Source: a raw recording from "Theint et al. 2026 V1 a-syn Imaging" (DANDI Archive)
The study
Lewy body dementias involve alpha-synuclein aggregates in cortical neurons and impaired visual perception. The authors inject primary visual cortex (V1) of Thy1-jRGECO1a mice with alpha-synuclein pre-formed fibrils, which seed aggregates, or a control solution, and image the awake mice through a cranial window over the following months.

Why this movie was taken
It is one of many recordings of spontaneous or visually evoked activity. Mouse 693, head-fixed, 2 months after injection (fibrils or control not stated); upper layers of V1, two-photon. Left: jRGECO1a fluorescence, brighter when neurons and their processes fire; it does not show aggregates. Right: rise above each pixel's 30th percentile in this clip, 0% (black) to +84% (white), smoothed; faint grain is photon noise. By protocol, gratings in one of 8 directions appear for 1 s, with 3 s of gray between, to the opposite eye; onsets and directions are not in the file. Excerpt of 600 of 1500 raw frames (10 per s), 4 averaged per frame: 150 frames 0.4 s apart, 0 to 59.6 s. Pixels 1.1 µm. Rigidly aligned; motion in depth remains, bleaching uncorrected. View may be rotated or mirrored.

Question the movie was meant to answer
How do neurons in this field behave while gratings are shown, and which, if any, change brightness, when and where?

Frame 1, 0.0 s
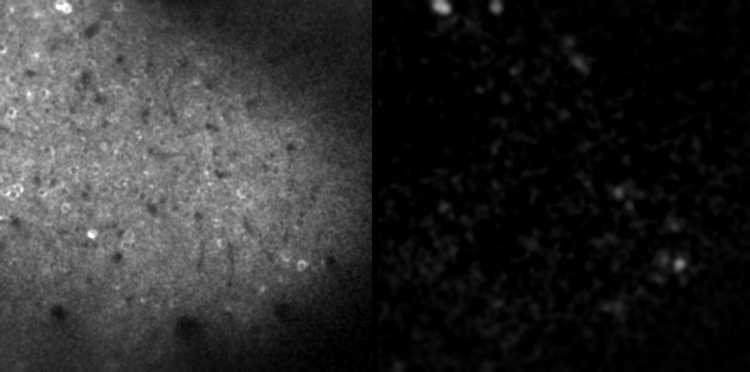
Excitatory neurons in the upper layers of V1 are mostly quiet as the clip opens, with only a few somata above their own baseline. Thy1 drives jRGECO1a mainly in pyramidal cells. When such a cell spikes, voltage-gated channels admit calcium, the indicator binds it and brightens within tens of milliseconds, then fades over several hundred. Many somata appear as rings because the indicator is largely kept out of the nucleus. The haze between them is neuropil, the mesh of dendrites and axons, and the dark gaps are probably vessels and unlabelled cell bodies.

In mouse V1, many such cells fire sparsely and prefer particular grating directions, so each 1 s grating should recruit a different subset, on top of spontaneous and behaviour-linked firing. The study asks whether seeded alpha-synuclein disturbs this; aggregates are invisible here and this mouse's treatment is unstated.

Now, cells at the top edge and a ring-shaped soma at the lower right have raised calcium, with a weaker rise in another ring-shaped soma nearby, while the neuropil stays near baseline. The brightest filled soma at lower left shows no clear rise, so its brightness is steady, perhaps from high expression or chronically high calcium. Without onset times, I cannot say whether a grating is showing.

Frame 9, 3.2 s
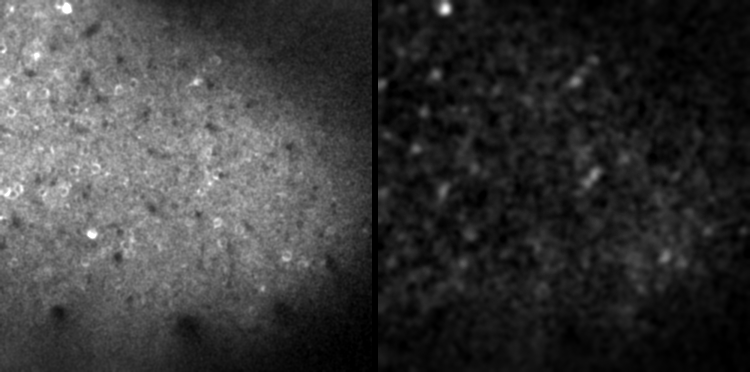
Excitatory neurons are firing in small, changing groups rather than as one population. At 0.4 s one soma in the lower middle has a calcium rise. By 1.2 s it has faded, and a near neighbour, another soma above it and others toward the bottom and lower right have brightened. Most of these weaken by 1.6 s and are near baseline by 2.0 s, as expected for brief spike bursts followed by calcium clearance and indicator unbinding. A bottom soma fires at 2.0 s and one toward the top at 2.4 s; weaker rises follow toward the top and centre at 2.8 to 3.2 s.

The 1.2 s group could share a grating preference or a behavioural drive; one episode cannot tell. Recurrence at 4 s intervals would favour gratings.

One top-edge soma stays raised throughout, longer than a single transient, so it is probably spiking repeatedly. Neuropil lifts at 1.2 s and again from 2.4 to 2.8 s, when it is stronger toward the upper left; by 3.2 s the lower right has caught up. The uneven part could be regional synaptic drive, while the shared part may include a change in collected light.

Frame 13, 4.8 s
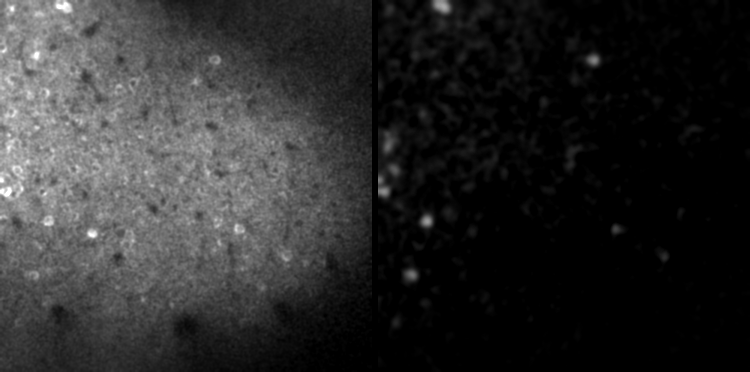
Firing passes between small sets of excitatory neurons again, while the neuropil falls quiet. Two neighbouring lower-right somata, faintly raised at 3.2 s, peak near 3.6 s and fade over the next second, a quick rise and slower decline that fits a spike burst with a tapering tail. As they fade, others take over: at 4.4 s a left-edge soma and one near the steady filled cell brighten sharply, then weaken by 4.8 s, while a ring-shaped soma toward the top stays raised across both frames.

This turnover could reflect a new grating direction, but spontaneous firing would look similar. Since directions vary, a 4 s rhythm need not reuse the same cells.

The top-edge soma finally weakens, suggesting its sustained firing is easing. By 4.8 s the whole image is about 7% dimmer than at 4.4 s, and neuropil signal has dropped to or below baseline, most completely in the lower right. Vessels and rings hold their places, so a large depth shift is unlikely; a loss of collected light shared by the field, with some extra fall in lower-right synaptic drive, fits better.

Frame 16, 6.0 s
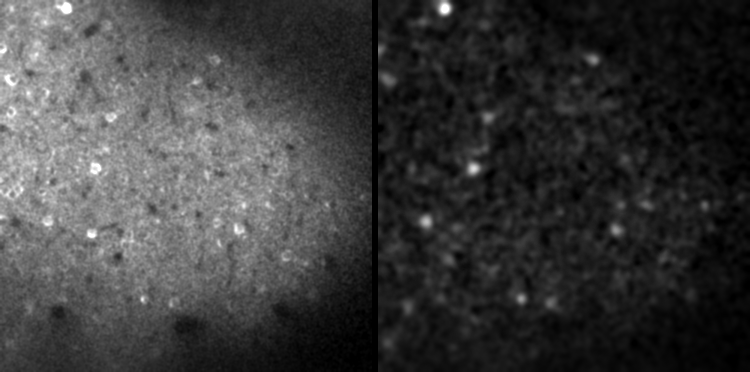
Excitatory neurons in the lower right now fire as a brief cluster, and activity then passes to a scattered set elsewhere. At 5.2 s the lower-middle soma that fired at 0.4 s becomes the brightest responder, together with its immediate neighbour, two weaker somata farther right and one at the bottom. The brightest fades sharply by 5.6 s and is near baseline by 6.0 s, while its neighbour stays raised, so that cell probably kept spiking.

By 6.0 s a ring-shaped soma left of centre fires strongly, with weaker rises above it and near the bottom. The soma near the steady filled cell, dim at 5.2 to 5.6 s, rises again, as does the top-edge soma, so its weakening was only a pause.

The 5.2 s cluster comes 4 s after the 1.2 s group and shares two of its cells, which fits grating timing, but one repeat is weak evidence. Neuropil recovers across the field within 0.4 s as the whole image brightens by about 8%. Returning synaptic drive is possible, but so uniform a change may also be collected light.

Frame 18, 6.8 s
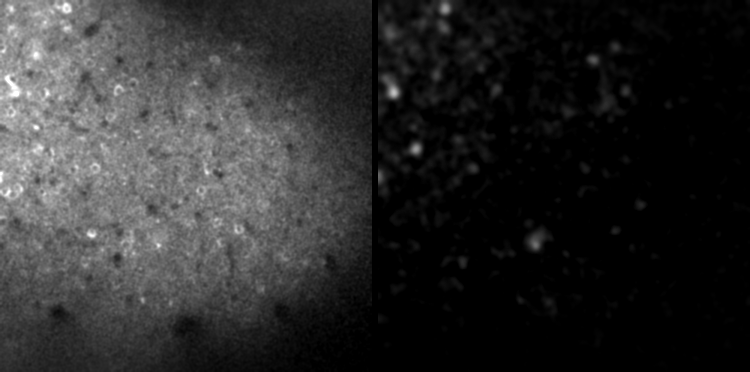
The 6.0 s group of excitatory neurons falls back toward baseline, while neuropil fades unevenly across the field. At 6.4 s the ring-shaped soma left of centre and the top-edge soma stay strongly raised while most others weaken, which fits continued spiking in those two and calcium clearance elsewhere. Both are much dimmer by 6.8 s. The soma near the steady filled cell steps down through 6.4 s to near baseline at 6.8 s. That is not too fast for a burst ending: in other Thy1-jRGECO1a mice the signal halves in 110 to 180 ms on average [PMC6181368].

Neuropil is already low on the right at 6.4 s but lingers at the upper left to 6.8 s, as it did at 2.8 s, about 4 s earlier. Gratings drive neuropil in other mouse V1 recordings [PMC5519560], so input to one part of the visual map is possible, although the 4.8 s dip was also deeper at the lower right. Rings and vessels hold their places, so depth motion need not be the cause.

New signals at 6.8 s, at the left edge, in a soma below it and in a diffuse patch with a bright point in the lower middle, are probably firing, the patch perhaps including a cell just out of focus.

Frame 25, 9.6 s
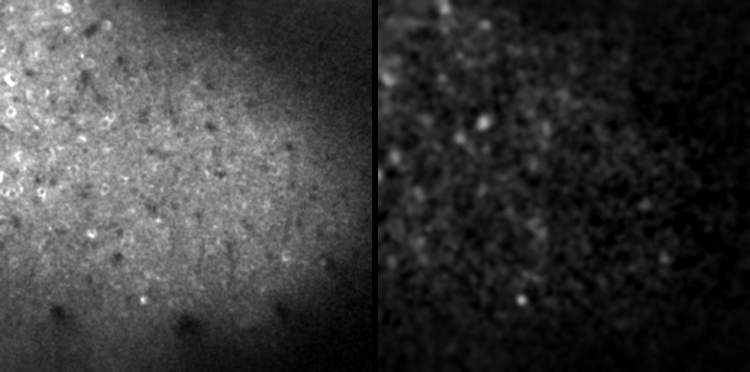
Excitatory neurons fire in overlapping turns, and some now hold raised calcium for longer than a brief transient. The soma below the left edge, left undecided at 6.8 s, climbs to a strong, steady signal at 7.2 to 7.6 s while neuropil stays low, so it was probably firing. It drops by 8.0 s, as fast as jRGECO1a allows once spiking stops.

At 8.0 s a soma left of centre and another toward the upper right fire strongly; the first steps down to a weak trace at 8.8 s. A right-hand soma stays raised from 7.6 to 9.2 s, and the lower-right ring that fired at 1.2, 3.6 and 5.2 s is raised again from 8.0 to 9.2 s, suggesting repeated spiking. A lower-left soma and a bottom soma are strong by 8.8 s.

Nothing like the 1.2 and 5.2 s clusters recurs at 9.2 s, so that particular rhythm gains no support, though another direction might recruit fewer cells here. By 9.6 s the bottom soma persists and a soma left of centre becomes the strongest responder. Neuropil returns with it, more strongly toward the upper left, as at 2.4 to 2.8 s and 6.4 to 6.8 s; the spacing is near 4 s, which would fit grating-driven input.

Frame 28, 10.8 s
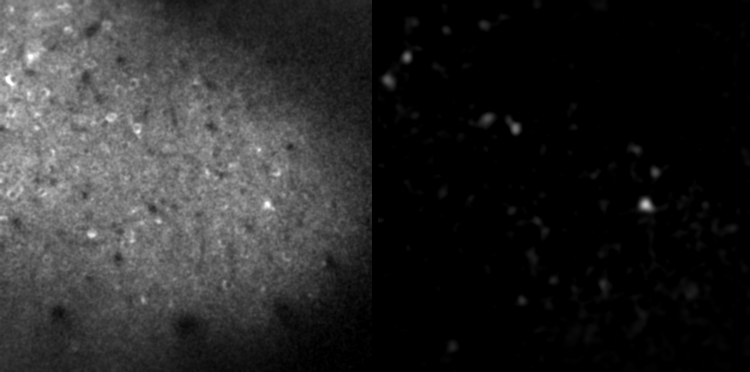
Excitatory neurons show a few separate calcium rises while neuropil swells toward the upper left and then collapses across the field. Neuropil is highest at 10.0 s, about twice as raised at the upper left as at the lower right, subsides at 10.4 s and drops to or below baseline nearly everywhere by 10.8 s. The upper-left surge follows those near 2.8 and 6.4 s at roughly 4 s spacing, so grating-driven input becomes more plausible.

The final drop is different: the whole image loses about 11% in 0.4 s, and the steady filled cell dims with it while rings and vessels stay in view. A loss of collected light, perhaps with some waning drive, fits this better than a depth shift.

The bottom soma is strong to 10.0 s, then steps down by 10.8 s, which fits its spiking ending. The right-hand soma that was raised from 7.6 to 9.2 s, weaker at 10.4 s, is the strongest responder at 10.8 s against the falling neuropil, so it probably fired again. The 9.6 s soma left of centre has gone by 10.0 s, and the neighbour that fired at 8.0 s is raised again at 10.8 s, a second burst in the same place.

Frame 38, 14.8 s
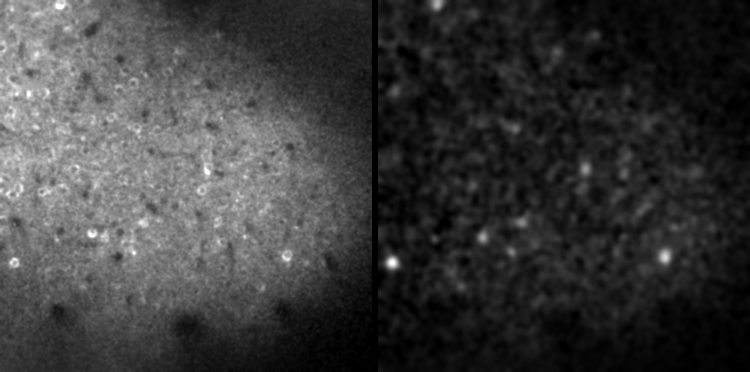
Excitatory neurons hand firing through small groups, fall almost silent, then become active again together with the neuropil. The right-hand soma raised at 10.8 s declines through 12.8 s. Two seconds is longer than jRGECO1a needs to clear, so a cell that stays in place this way was probably still spiking at a falling rate. A soma in the lower part of the field peaks at 11.2 s and declines stepwise to 12.8 s in the same manner, while two adjacent somata toward the top peak at 12.0 s and are gone by 12.8 s.

At 12.8 to 13.2 s neuropil rises only toward the lower right while the upper left stays below baseline, the reverse of the earlier upper-left surges. So local a rise suggests regional synaptic drive. By 13.6 s nearly every cell is at baseline.

At 14.0 s a soma in the lower middle fires and is weaker by 14.8 s. By then strong rises appear in left-edge and lower-right somata, with others at the top edge, centre and beside the steady filled cell. Neuropil climbs over the same period while rings stay sharp, so shared drive, visual or arousal-related, is plausible, though collected light may also have recovered.

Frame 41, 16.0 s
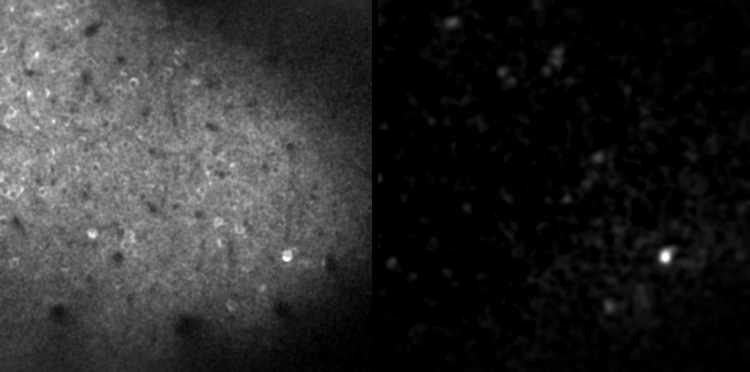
One lower-right excitatory neuron keeps firing while the more widespread activity around it ends. Its soma is already raised at 14.8 s, reaches the top of the display range by 15.2 s and is still the strongest responder at 16.0 s, so it is probably spiking repeatedly. At 15.6 s faint thin streaks run from near it, possibly calcium in its dendrites.

Other neurons respond more briefly. Two somata toward the upper left fire sharply at 15.2 s, weaken by 15.6 s and are almost at baseline by 16.0 s, fitting short bursts and calcium clearance. The left-edge soma is strongest at 14.8 s, weaker from 15.2 to 15.6 s and near baseline by 16.0 s. This 14.8 to 15.2 s activity falls off the 1.2 and 5.2 s rhythm, so it adds no support for that timing.

Neuropil stays raised until 15.6 s, then drops to or below baseline by 16.0 s, least at the lower right around the active cell. The whole image dims by about 7% and the steady filled cell dims with it, so a loss of collected light probably contributes; what remains at the lower right is more likely regional drive than tilt, as rings and vessels hold their places.

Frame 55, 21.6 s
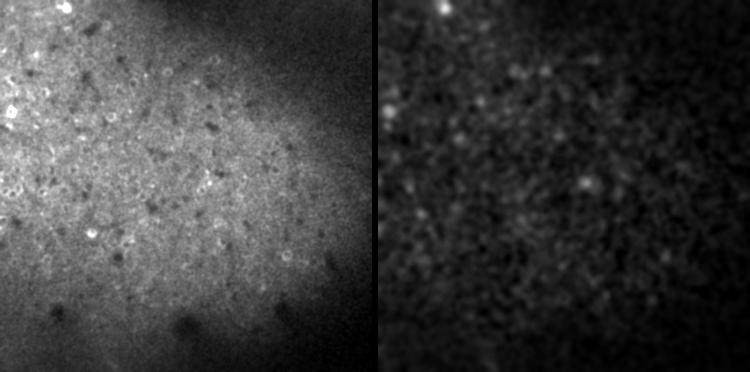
The lower-right excitatory neuron fires in at least two bouts while other cells take shorter turns. Its soma is still strong at 16.8 s, steps down at 17.2 s and stays near baseline from 17.6 to 18.4 s, a true pause in a cell that fades in place. It climbs again at 18.8 s, is bright at 19.2 and 19.6 s and once more at 20.4 s, then declines to a dim ring by 21.6 s.

Elsewhere, two neighbouring somata right of centre fire at 16.8 s. A cell beside the steady filled neuron peaks at 18.0 to 18.4 s, fades by 19.2 s and rises a second time at 20.4 s before ending by 20.8 s, so it too fired in bouts. A soma below it rises at 18.8 s, and an upper-left soma fires strongly at 20.0 and 20.4 s.

Neuropil falls to or below baseline at 20.8 s, as the image dims by about 7%, then rises broadly by 21.6 s, especially toward the upper left, as top-edge and left-edge somata brighten. That upper-left bias resembles the surge at 9.6 to 10.4 s, 12 s earlier, which is a whole number of 4 s grating cycles. Visual drive is therefore possible, though arousal could do the same.

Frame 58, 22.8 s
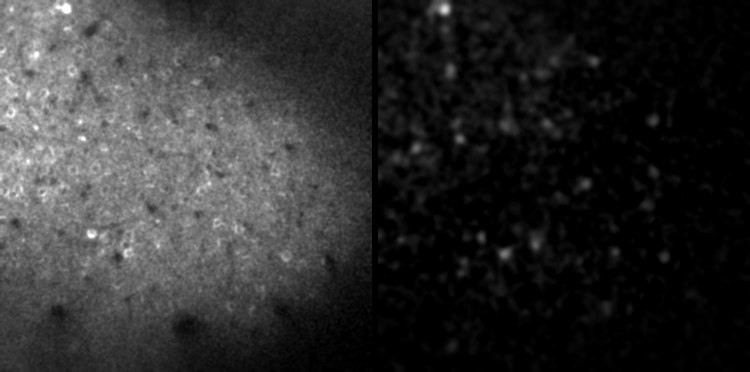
A top-edge excitatory neuron sustains its firing while other neurons respond in shorter, overlapping turns. Its soma, already raised at 21.6 s, is strong at 22.0 and 22.4 s and only somewhat weaker at 22.8 s, longer than one brief transient and so probably repeated spiking. A small bright structure toward the upper left also stays raised throughout, whereas the left-edge soma has faded by 22.0 s.

A soma right of centre in the lower half peaks at 22.0 s and weakens in place by 22.4 s. Two somata toward the top are strongest at 22.4 s and drop by 22.8 s, fitting short bursts and calcium clearance.

Neuropil stays raised until 22.4 s, then falls to or below baseline by 22.8 s except toward the upper left. The same lopsided pattern ended at 6.8 s, 16 s or four grating cycles earlier. A tilt would have no reason to keep that spacing, so upper-left drive from the gratings is a better candidate, while the 8% dimming of the whole image at 22.8 s may be collected light. The cluster appearing at 22.8 s near the steady filled cell includes a sharp bright ring, so modest firing is likely there.

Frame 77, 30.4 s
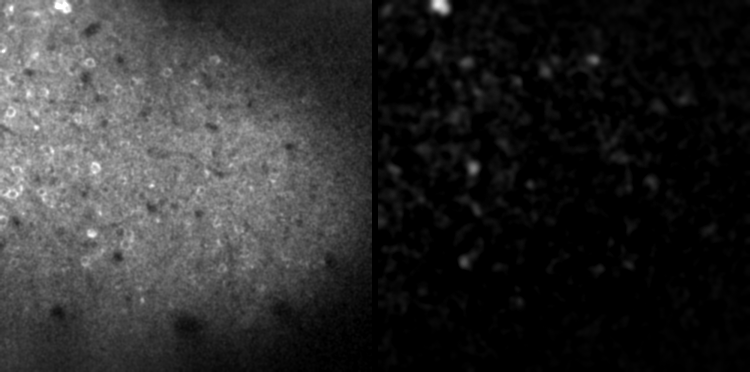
Lower-right excitatory neurons take over as a cluster, then activity contracts to a few scattered cells. At 23.2 s a soma near the centre and the lower-right ring fire strongly; at 23.6 s the whole image dims by about 11% and hides nearly everything. By 24.0 s three lower-right somata are raised. Two strengthen by 25.2 s, while the third, the same ring, weakens, is near baseline by 26.4 s and fires again from 27.2 to 28.8 s. At 26.4 s the strongest lower-right signal comes from a neighbour about 15 µm from one of that pair, so firing probably moved between adjacent cells.

The top-edge neuron fires in bouts: one lasts from 24.8 to 28.4 s, with pauses at 23.6 to 24.4 s and 28.8 to 29.2 s and a return by 29.6 to 30.4 s. A rise held for over 3 s needs repeated spiking.

Neuropil is raised at 24.0 s, 24.8 to 25.2 s and 26.0 to 26.4 s, with sharp dips between, and is low by 29.2 s. The central soma is raised again at 27.2 and 29.2 to 29.6 s, so it fired more than once. At 30.4 s the ring left of centre that fired at 6.0 to 6.4 s brightens, six grating cycles later, as does a soma toward the top.

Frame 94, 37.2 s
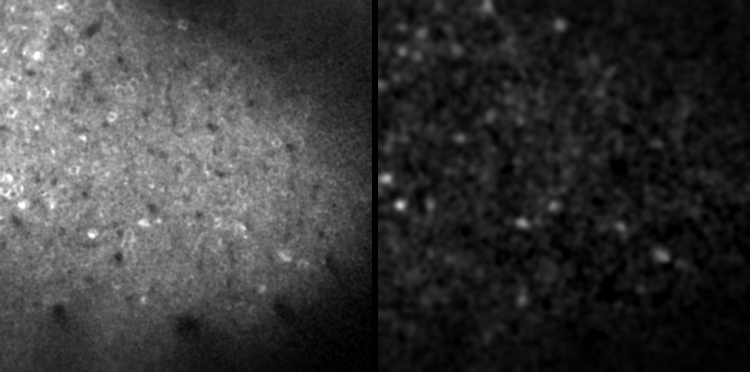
Excitatory neurons fire in small sets, almost all fall silent together, then become active again with the neuropil. At 31.2 s the whole image is about 12% below its usual brightness, and the steady filled cell dims as much, so this blackout is mainly lost light. As it lifts, the lower-right ring is weakly raised at 31.6 s, falls back at 32.4 s, then fires strongly at 32.8 and 33.2 s, steps down by 33.6 s and is gone by 34.8 s, as expected when a spike burst ends.

At 31.6 s neuropil is raised only toward the lower right, but from 33.6 to 34.4 s it is raised toward the upper left, so the two regions alternate. At 34.4 s a lower-middle soma and one toward the top fire. By 34.8 s the image has dimmed by another 11%, which exaggerates any real lull.

By 36.0 s a soma near the steady filled cell and another at the lower right fire. At 37.2 s the first is near baseline, while left-edge, lower-middle and lower-right somata are bright, one at or beside the 32.8 s responder. Neuropil rises too, most toward the upper left. These rises began by 36.8 s, so they are only loosely on the 1.2 and 5.2 s phase.

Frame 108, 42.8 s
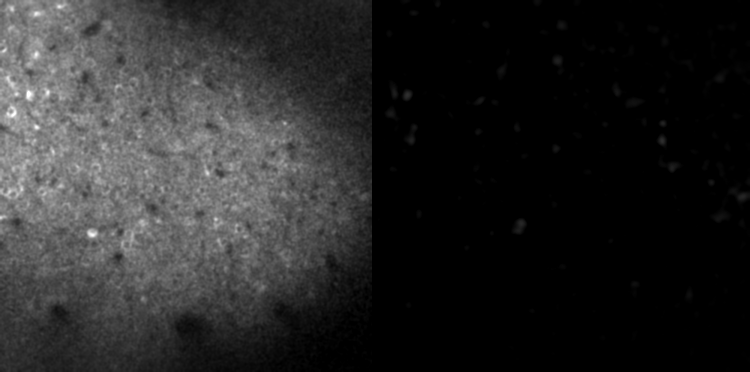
Excitatory neurons hand firing from one small group to another, then the whole field darkens. The 37.2 s group is mostly gone by 38.0 s, consistent with short bursts followed by calcium clearance, while a soma left of centre fires. A soma just below the steady filled cell fires in two bursts: it peaks at 38.8 s, weakens but stays raised to 40.0 s, peaks again at 40.4 to 40.8 s as a close neighbour brightens, and is near baseline by 42.0 s. The ring raised near there at 42.0 s is a different cell, about 25 µm away.

An upper-left soma fires at 39.6 to 40.0 s and a central soma from 40.0 s. A right-edge soma stays raised from 39.6 to 42.0 s.

Neuropil is raised from 38.4 s, favours the right at 40.0 s and shifts to the left at 41.6 s, when an upper-left ring and others fire. It falls to or below baseline almost everywhere by 42.8 s as the image loses about 10% in 0.4 s. The steady filled cell dims by a similar share, and rings and vessels stay sharp, so lost light explains much of this darkness and neuronal silence cannot be read from it. The change is too abrupt for bleaching.

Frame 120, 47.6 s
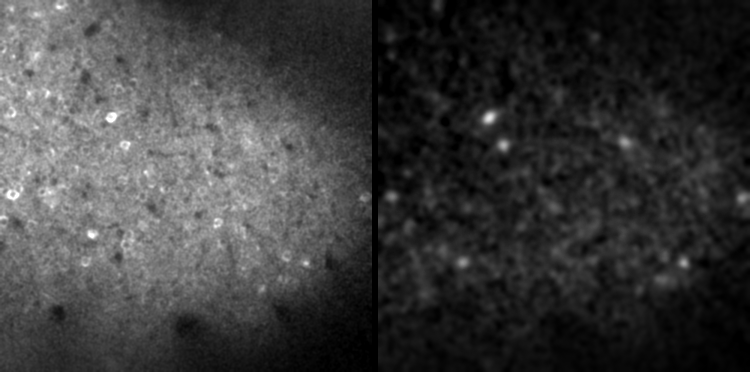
Excitatory neurons come out of the darkening one by one, then fire in two scattered groups. At 43.6 s an upper-left soma fires strongly while neuropil is at or below baseline nearly everywhere. It is weaker in the same place at 44.4 s and gone by 45.2 s, a decline slow enough that spiking probably tapered off. At 44.0 s a left-side soma and the soma below the steady filled cell fire too.

At 46.4 s a left-side group fires together with raised left-hand neuropil: two somata near the left edge, the ring beside the filled cell and, more weakly, the soma below it. By 47.6 s two other somata about 35 µm apart, left of centre, are the strongest responders; the lower was already faintly raised at 46.8 s. A soma right of centre and a lower-right soma also rise, the latter faintly raised at 44.4 to 44.8 s. The right-edge soma is raised in most frames, suggesting repeated spiking.

Neuropil is low at 45.2 s and again at 46.8 to 47.2 s. Between 47.2 and 47.6 s the whole image jumps by over 20%, dim margins included, with rings and vessels unmoved. So uniform a jump is probably collected light, which makes the final neuropil rise look larger than it was.

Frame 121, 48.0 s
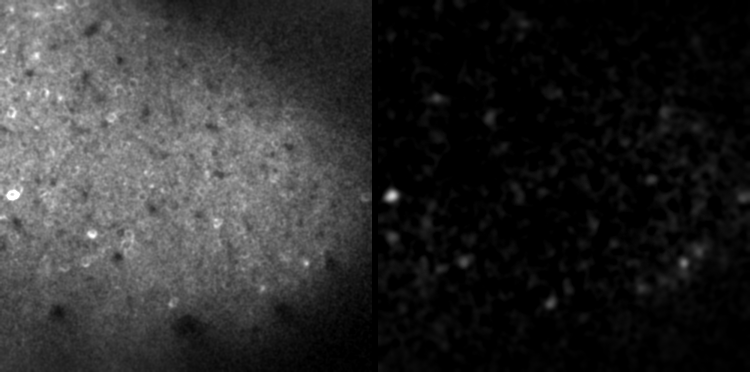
The scattered group of excitatory neurons falls back within 0.4 s, and a left-edge neuron becomes the strongest responder. Its soma, weakly raised at 47.6 s, brightens sharply by 48.0 s while neuropil drops to or below baseline. It was already in view as a ring, so a fresh spike burst is the likeliest reading, and a cell filling with signal will look fuller.

Of the pair left of centre, the upper soma keeps a weak trace as a dim ring, which could be calcium clearing after a burst. The lower one loses its rise outright, as does the soma right of centre. Losses within 0.4 s need no focal shift, because jRGECO1a in these mice can halve its signal in under 200 ms [PMC6181368]. The whole image dims by about 10% at the same time, which lowers every cell a little and accounts for most of the neuropil drop.

The soma below the steady filled cell and the lower-right soma stay raised but weaken, consistent with bursts ending. A bottom soma appears as a ring with a modest rise, probably weak firing.

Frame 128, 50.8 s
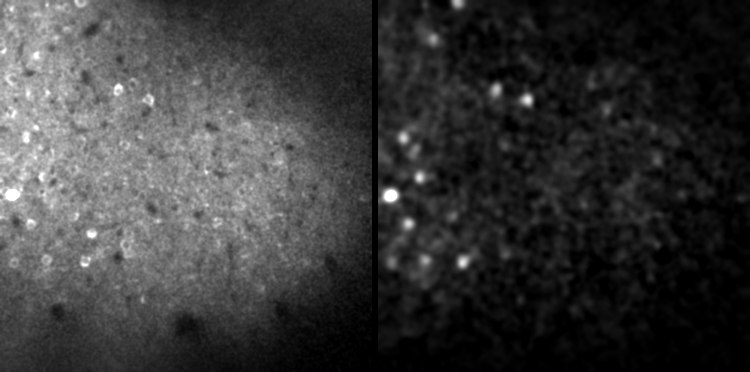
Excitatory neurons pass through another lull, then recruit one of the clip's larger groups, concentrated in the left half. The left-edge soma has already returned to a dim ring at 48.4 s. At 48.8 s a soma left of centre is the main responder; it weakens at 49.2 s and is gone by 49.6 s, when neuropil is at or below baseline nearly everywhere.

From 50.0 s calcium builds over successive frames: the left-edge soma, a cell below it and the soma just below the steady filled cell strengthen, and by 50.8 s two upper neighbours and several more left-side somata join. A ring beside the filled cell peaks at 50.0 s and fades in place, fitting a short burst. This staggered recruitment, with rings sharp, favours real firing from shared drive.

Three of these cells, the one below the left-edge soma, the ring beside the filled cell and the soma below it, fired together at 46.4 s as left-side neuropil rose, about 4 s before. The upper-left neuropil surges at 6.4, 10.0, 22.0 to 22.4, 34.4 and 41.6 to 42.0 s fall close to the same 4 s phase. That makes gratings the best candidate for the drive, although arousal could add to it.

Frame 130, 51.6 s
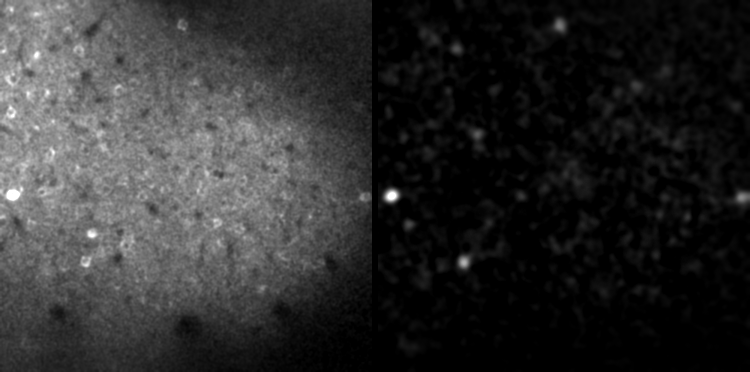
The large left-side group of excitatory neurons breaks up within 0.4 s, leaving the left-edge neuron firing almost alone. Its soma stays near the top of the display range from 50.8 to 51.6 s while neuropil sinks to or below baseline nearly everywhere. Sustained, repeated spiking is the likely reading, since a single burst would have cleared. The soma just below the steady filled cell also stays raised, so it too probably keeps spiking at a lower rate.

The two upper neighbours lose their rise outright by 51.2 s. One remains visible as a dim ring at 51.2 and 51.6 s, so it has stayed in focus and its burst has simply ended. A left-side soma above the left-edge neuron weakens in place first and is near baseline by 51.6 s.

The group's brief life, from 50.0 to 51.2 s, is about what a 1 s grating would produce, while the left-edge neuron outlasts it. By 51.6 s a top ring and the right-edge soma rise modestly as neuropil falls, and may be firing.

